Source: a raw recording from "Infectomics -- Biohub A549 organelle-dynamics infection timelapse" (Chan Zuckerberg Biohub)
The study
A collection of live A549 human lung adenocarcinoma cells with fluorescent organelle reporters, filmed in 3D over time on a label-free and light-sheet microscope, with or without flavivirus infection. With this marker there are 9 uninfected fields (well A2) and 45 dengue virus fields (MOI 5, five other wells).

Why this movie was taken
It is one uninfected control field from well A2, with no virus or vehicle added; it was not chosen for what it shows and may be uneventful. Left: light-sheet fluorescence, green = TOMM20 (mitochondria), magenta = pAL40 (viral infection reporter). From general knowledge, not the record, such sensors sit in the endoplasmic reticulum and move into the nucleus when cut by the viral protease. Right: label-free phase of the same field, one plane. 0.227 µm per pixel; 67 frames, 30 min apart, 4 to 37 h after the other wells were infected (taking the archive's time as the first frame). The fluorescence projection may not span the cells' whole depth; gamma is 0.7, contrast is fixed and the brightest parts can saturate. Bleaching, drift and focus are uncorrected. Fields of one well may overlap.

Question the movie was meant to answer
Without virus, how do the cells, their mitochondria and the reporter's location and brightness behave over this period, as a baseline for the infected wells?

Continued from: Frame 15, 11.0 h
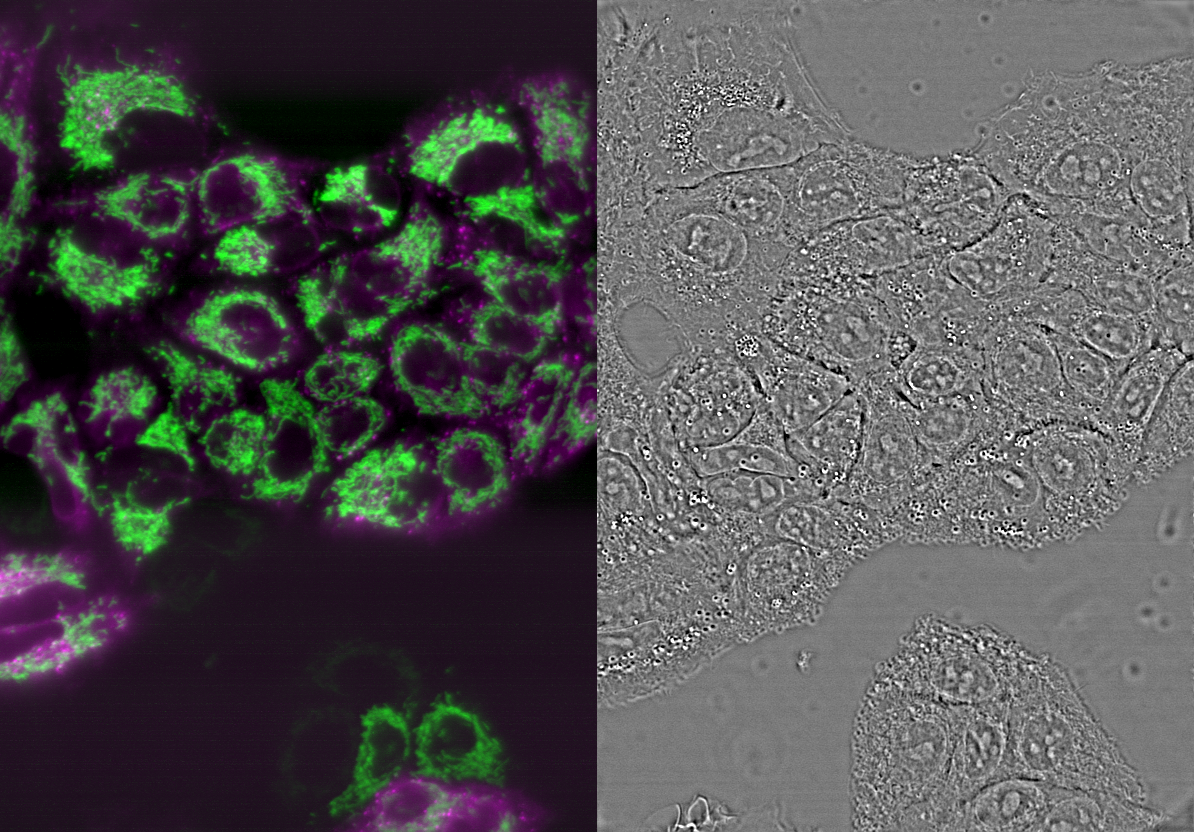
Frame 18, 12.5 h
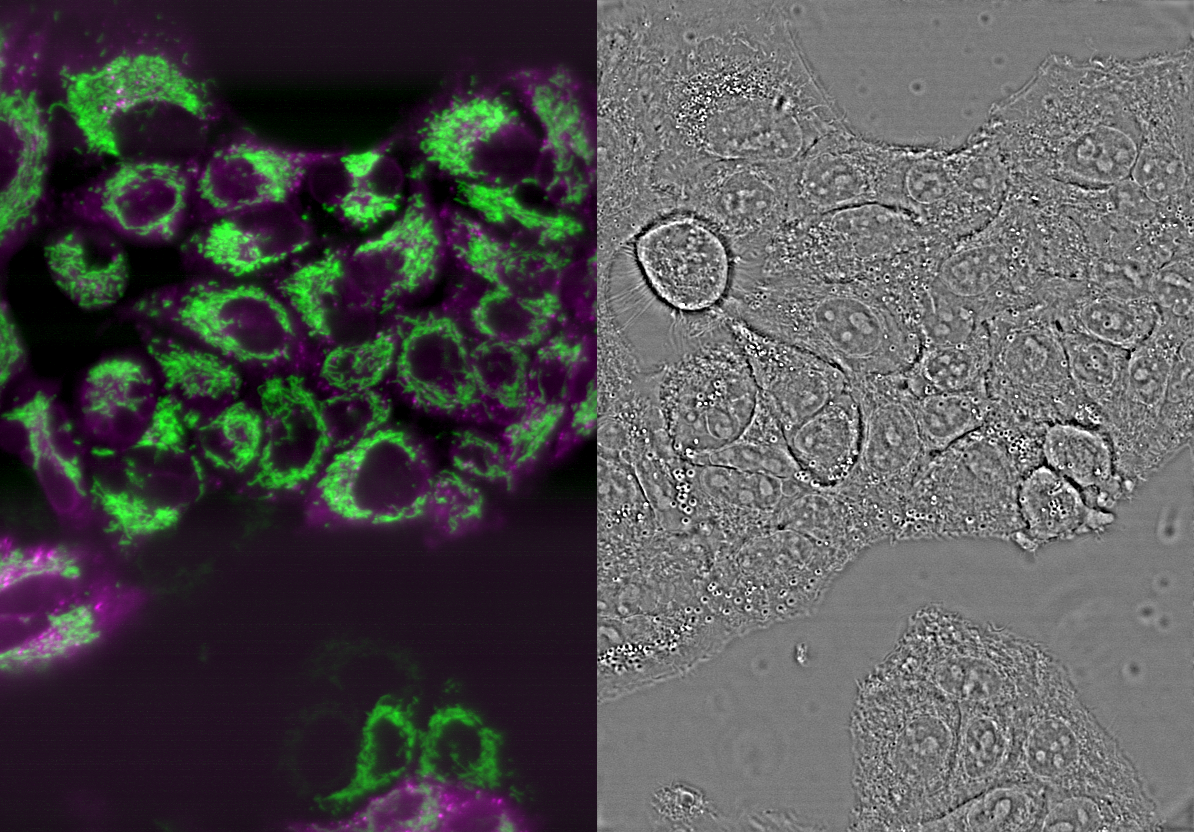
A cell at the lower right margin of the large sheet divides, and the cell bordering the enclosed gap is probably entering mitosis. The margin cell is flat at 11.5 h, with mitochondria ringing its nucleus. It is a refractile sphere with short scattered mitochondria at 12.0 h, and two blebbing daughters at 12.5 h, the same rapid course as earlier divisions.

The gap-bordering cell stays flat until 12.0 h, then rounds with fibres radiating all around, probably retraction fibres. Its mitochondria shrink inward but keep their crescent around a clear region, suggesting an early stage; division must confirm this. The gap had narrowed to roughly 35 µm² by 12.0 h but reopens to about 80 µm² as this cell pulls in, so sealing depends on spread neighbours and is reversible.

At the upper margin, phase now resolves two nuclei on either side of the packed mitochondria in the daughter with two nuclear gaps, with no clear cell border between them, which favours a binucleate cell.

Beside the dividing cell, mitochondria that covered a flat neighbour's nucleus withdraw into a ring by 12.0 h, again supporting cytoplasmic overlap. No interphase cell shows clear new nuclear accumulation of reporter.

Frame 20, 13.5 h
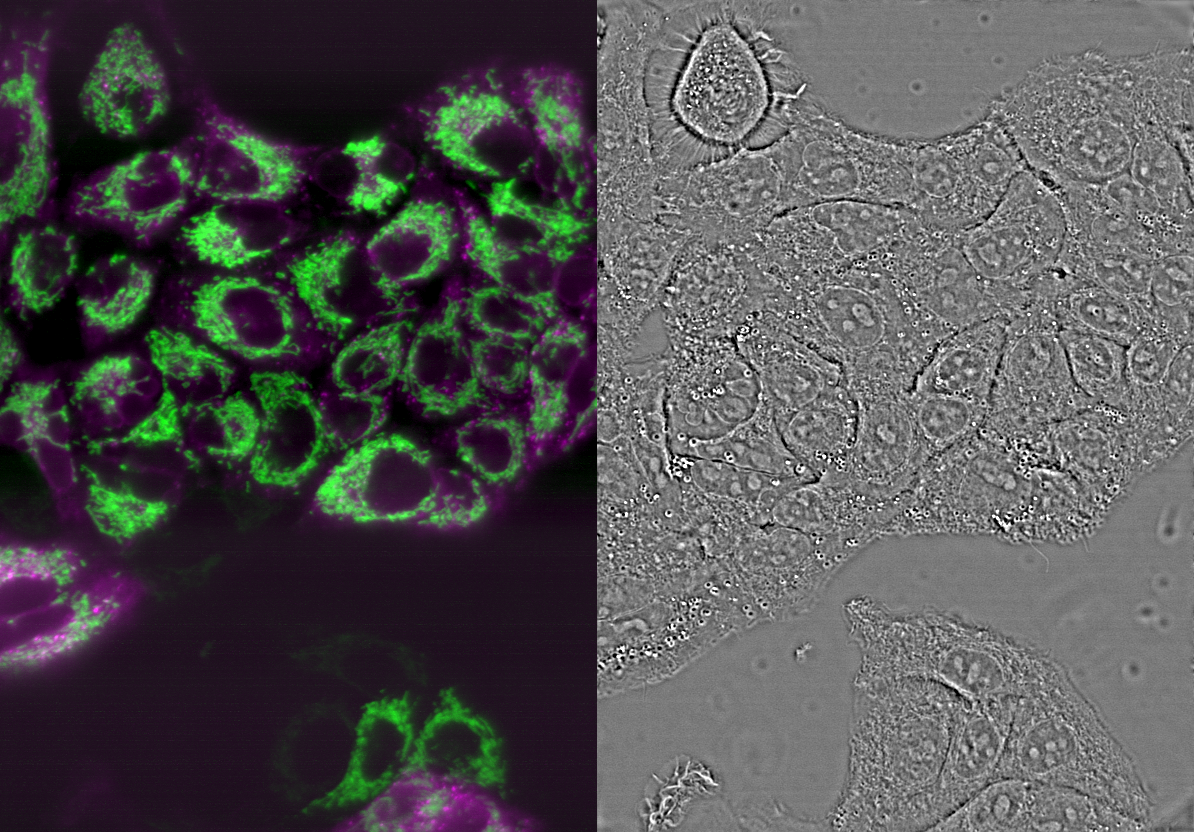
The cell beside the enclosed gap has divided, confirming its mitosis. By 13.0 h, two mitochondria-bearing daughters lie apart, one still spindle-shaped and refractile and the other already flattening. By 13.5 h both are flat and mitochondria curve around their nuclear regions. Because separation followed within 30 min, the crescent at 12.5 h need not have marked an early stage, as I suggested. The daughters respread and shrink the gap again, although a small opening remains, supporting the idea that its size follows the rounding and spreading of bordering cells.

The lower-margin daughters flatten by 13.0 h and recover longer perinuclear mitochondria.

A large cell at the upper margin is probably entering mitosis. Still flat at 13.0 h, with a dense mitochondrial cap beside its nucleus, it is rounded by 13.5 h, with probable retraction fibres around it and short mitochondria throughout. Reporter puncta mix with them, again without needing cleavage. Flat cells show no clear progressive nuclear accumulation of reporter.

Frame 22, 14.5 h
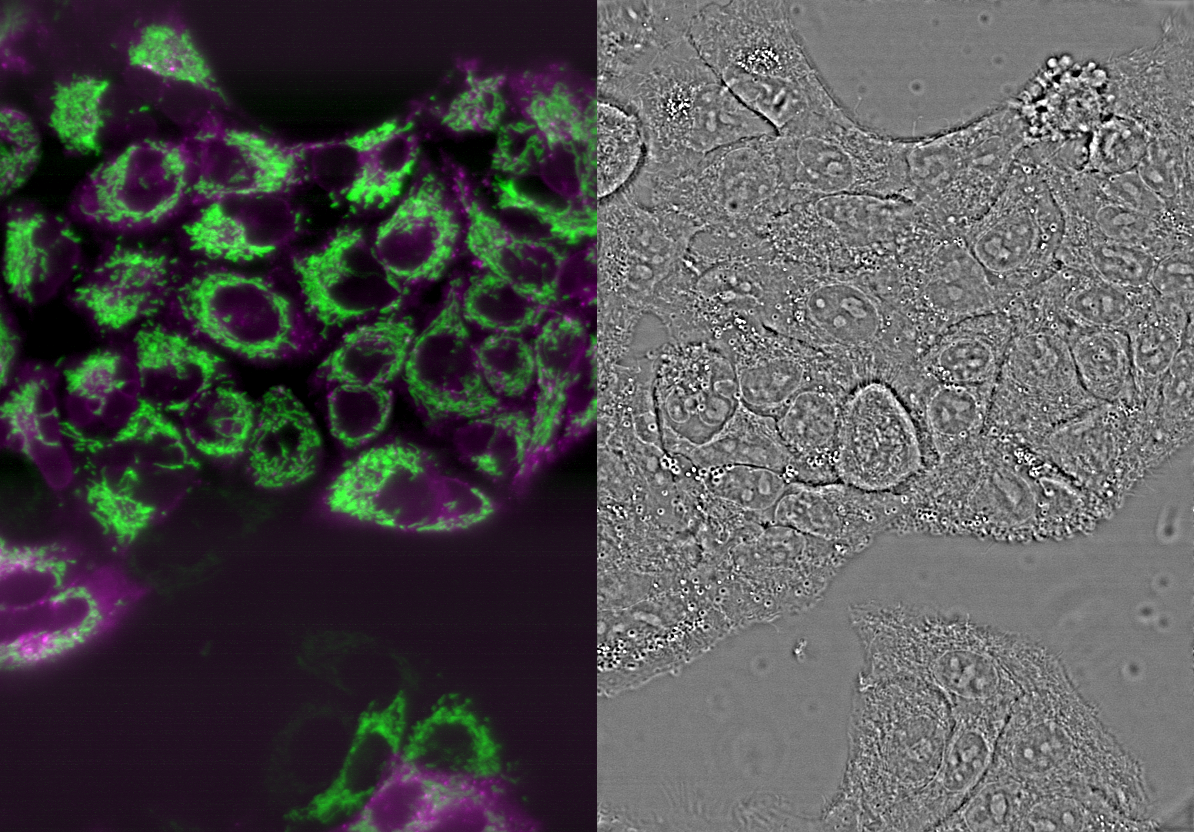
The large cell at the upper margin has divided, confirming its mitosis: by 14.0 h two flattening daughters occupy its site. TOMM20 marks a ring of mitochondria around one daughter's nucleus at that point. By 14.5 h this network has gathered into a compact clump beside the nucleus, so network position is still changing after respreading.

Across the recess, another margin cell goes from flat at 13.5 h to rounded at 14.0 h, then by 14.5 h becomes a cluster of large blebs beside a smaller rounded cell. Contractile blebbing during cytokinesis is likely given the timing, but these blebs exceed those of earlier divisions, so apoptosis is possible; respreading would distinguish them.

Deep in the sheet, a cell that was flat at 14.0 h is now round and refractile, with its long mitochondrial arcs replaced by shorter pieces around a small clear centre, probably the chromosome region in mitosis. A cell at the left edge has also rounded. Flat cells show no clear new nuclear reporter accumulation.

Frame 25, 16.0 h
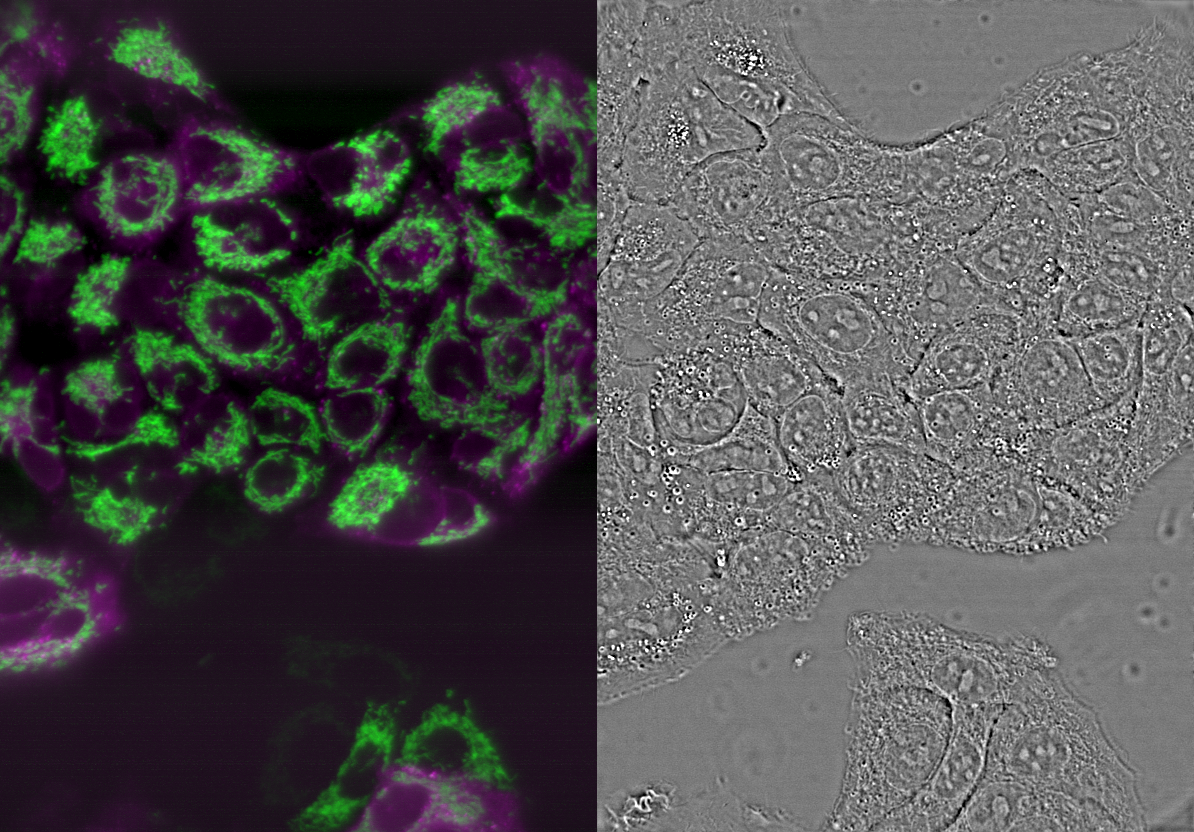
Two mitoses resolve within this interval, and the blebbing margin cell proves to be dividing rather than dying. By 15.0 h its blebs have been drawn back and the site has flattened. By 15.5 h two nuclei lie there beside clustered mitochondria, so the large blebs probably came from cortical contraction during cytokinesis.

The deep cell splits into two refractile daughters by 15.0 h, each with short mitochondria. Half an hour later both are flat and TOMM20 marks continuous-looking mitochondrial rings around clear nuclei, which enlarge by 16.0 h as nucleoli appear. Network rebuilding thus accompanies respreading, and reporter stays largely outside both nuclei, unlike in the earlier daughter. The left-edge cell has also lost its rounded outline, but division cannot be confirmed there.

In a lower-edge cell, the mitochondrial crescent compacts to one side by 15.0 h, leaving diffuse reporter across the region that includes its nucleus. Overlapping ER is likelier than cleavage. Elsewhere, mitochondria come and go over interphase nuclei.

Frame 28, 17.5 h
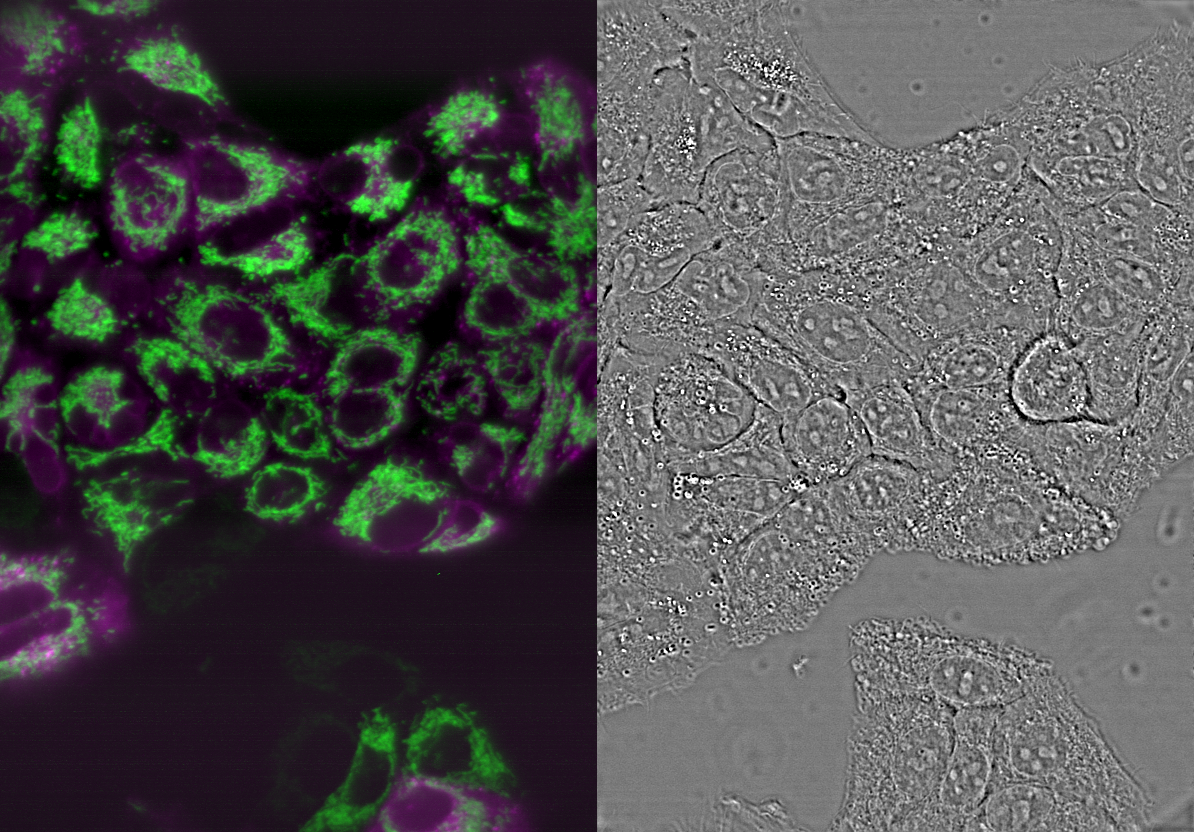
A cell in the right half of the large sheet is probably entering mitosis, so proliferation continues even among close neighbours. It stays flat through 17.0 h, but the mitochondria that ringed its clear nucleus at 16.5 h already spread across most of that gap. By 17.5 h it has contracted into a refractile body with pointed attachments to its neighbours, and TOMM20 marks short, sparse mitochondria around a small dark centre, probably the chromosome region. Network rearrangement thus appears before obvious rounding here, perhaps as prophase begins, although chance overlap is possible because flat cells show similar changes. Division must confirm mitosis.

The bordering cells have almost sealed the sheet's internal gap: their thin margins approach across it and leave only a narrow slit by 17.0 h.

In interphase, the network also moves without fragmenting: a cell below the upper margin gathers its mitochondrial crescent on one side of its nucleus, and a lower-edge cell exposes a nuclear gap that mitochondria had covered. That gap reveals diffuse reporter, probably from overlapping ER. Apparent nuclear signal therefore depends partly on mitochondrial position, and no flat cell shows clear progressive nuclear accumulation.

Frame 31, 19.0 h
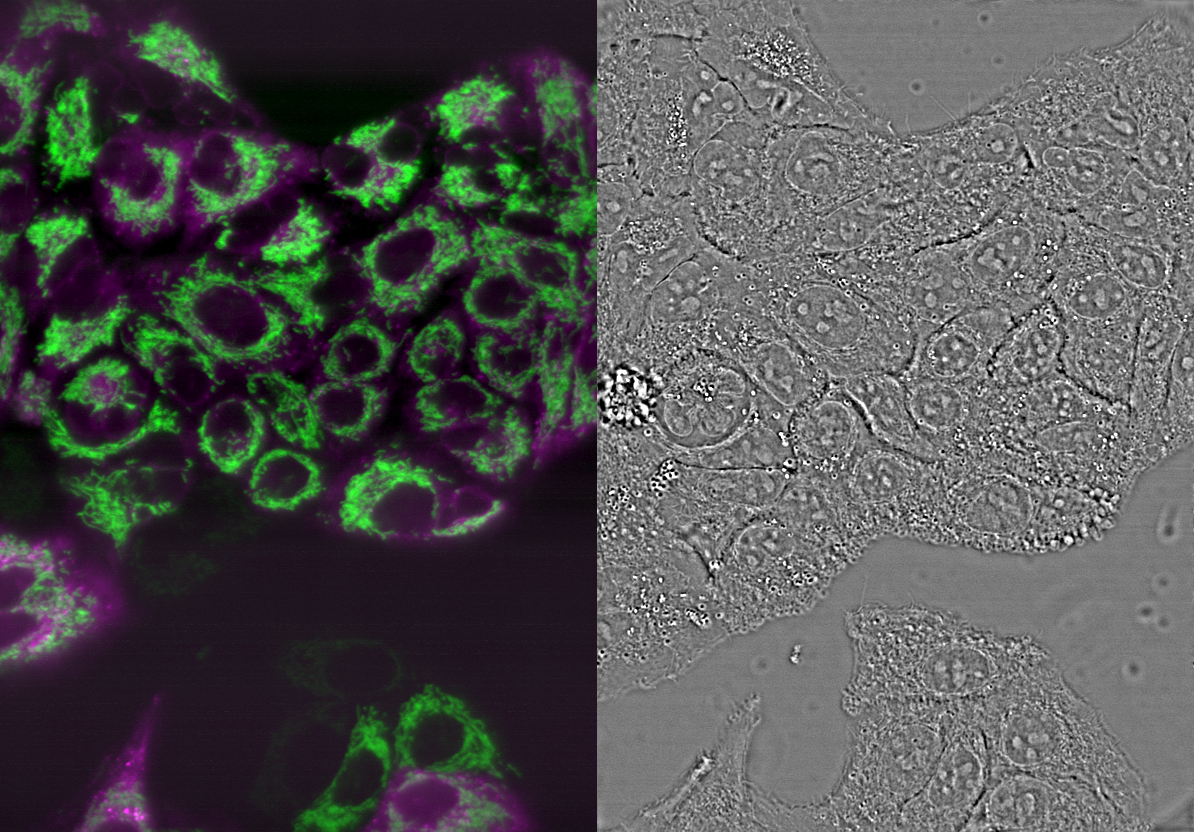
Cell loss now accompanies division in this uninfected field. At the left edge of the large sheet, a flat cell with branched mitochondria at 17.5 h becomes a tight cluster of highly refractile blebs by 18.0 h, its TOMM20 and reporter collapsing inward; by 18.5 to 19.0 h its TOMM20 is broken into separate spots. Unlike the margin cell's mitotic blebs, these persist to 19.0 h without respreading, so apoptosis is likely, with caspase-driven contraction fragmenting the surface. The blebs alone cannot identify the pathway, but some death in the infected wells would therefore not require virus. Beside the dying cell, a small smooth area, possibly bare substrate, is exposed at 18.0 h where the internal gap had nearly closed, and neighbours cover it by 19.0 h, so the sheet seals despite the loss.

The contracted cell in the right half has divided, confirming mitosis: two small refractile daughters at 18.0 h are flat by 18.5 h, with mitochondria looping around their nuclear regions.

Below, a reporter-rich cell extends a tapering protrusion into open substrate, its tip changing from blunt to pointed, probably through actin-driven exploration. Near the upper margin, a cell's mitochondria withdraw from over its nucleus into a crescent, exposing diffuse reporter, again more likely overlapping ER than cleavage.

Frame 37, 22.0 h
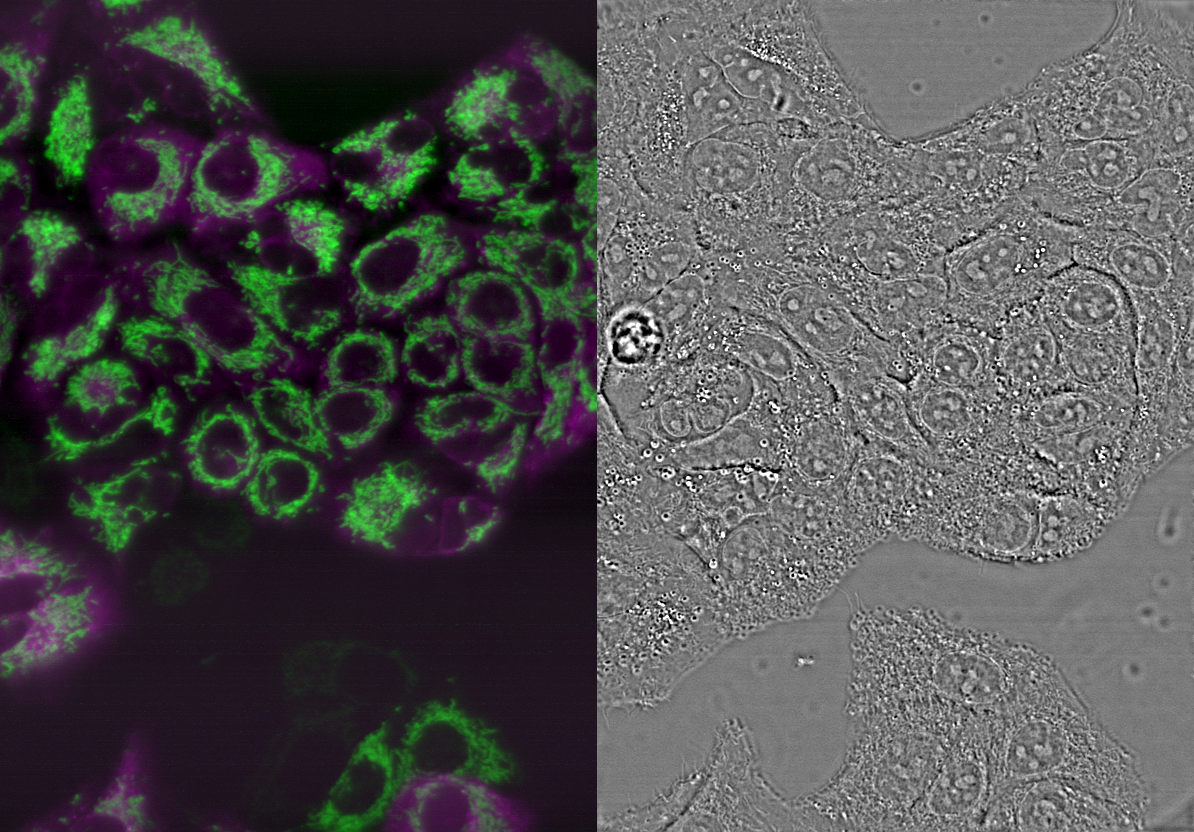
Division pauses in this interval: no living cell rounds up between 19.0 and 22.0 h. Earlier mitotic cells were usually caught rounded or blebbing at this sampling, so a real lull is likely, although chance or crowding could explain it.

The dying cell's blebs coalesce into a compact refractile body by 20.0 h, which shifts along its still-flat neighbours and does not respread. This strengthens the case for death, probably apoptosis, with the remnant neither cleared nor visibly engulfed.

Living cells mainly rearrange their mitochondria. At the lower margin, a nuclear crescent packs into a dense mass by 21.5 h, while deep in the sheet a network draws out into long threads as its nucleus elongates, arguing against wholesale fragmentation. One left-hand cell has an abnormal nucleus, which phase resolves into at least two rounded lobes within a smooth cell outline. Its mitochondria persistently ring a reporter-rich centre beside the lobes, perhaps ER around the centrosome; the lobes may record a faulty earlier division.

The reporter-rich cell's protrusion retracts by 19.5 h and later re-forms, consistent with reversible exploration. No nucleus shows sustained reporter accumulation.

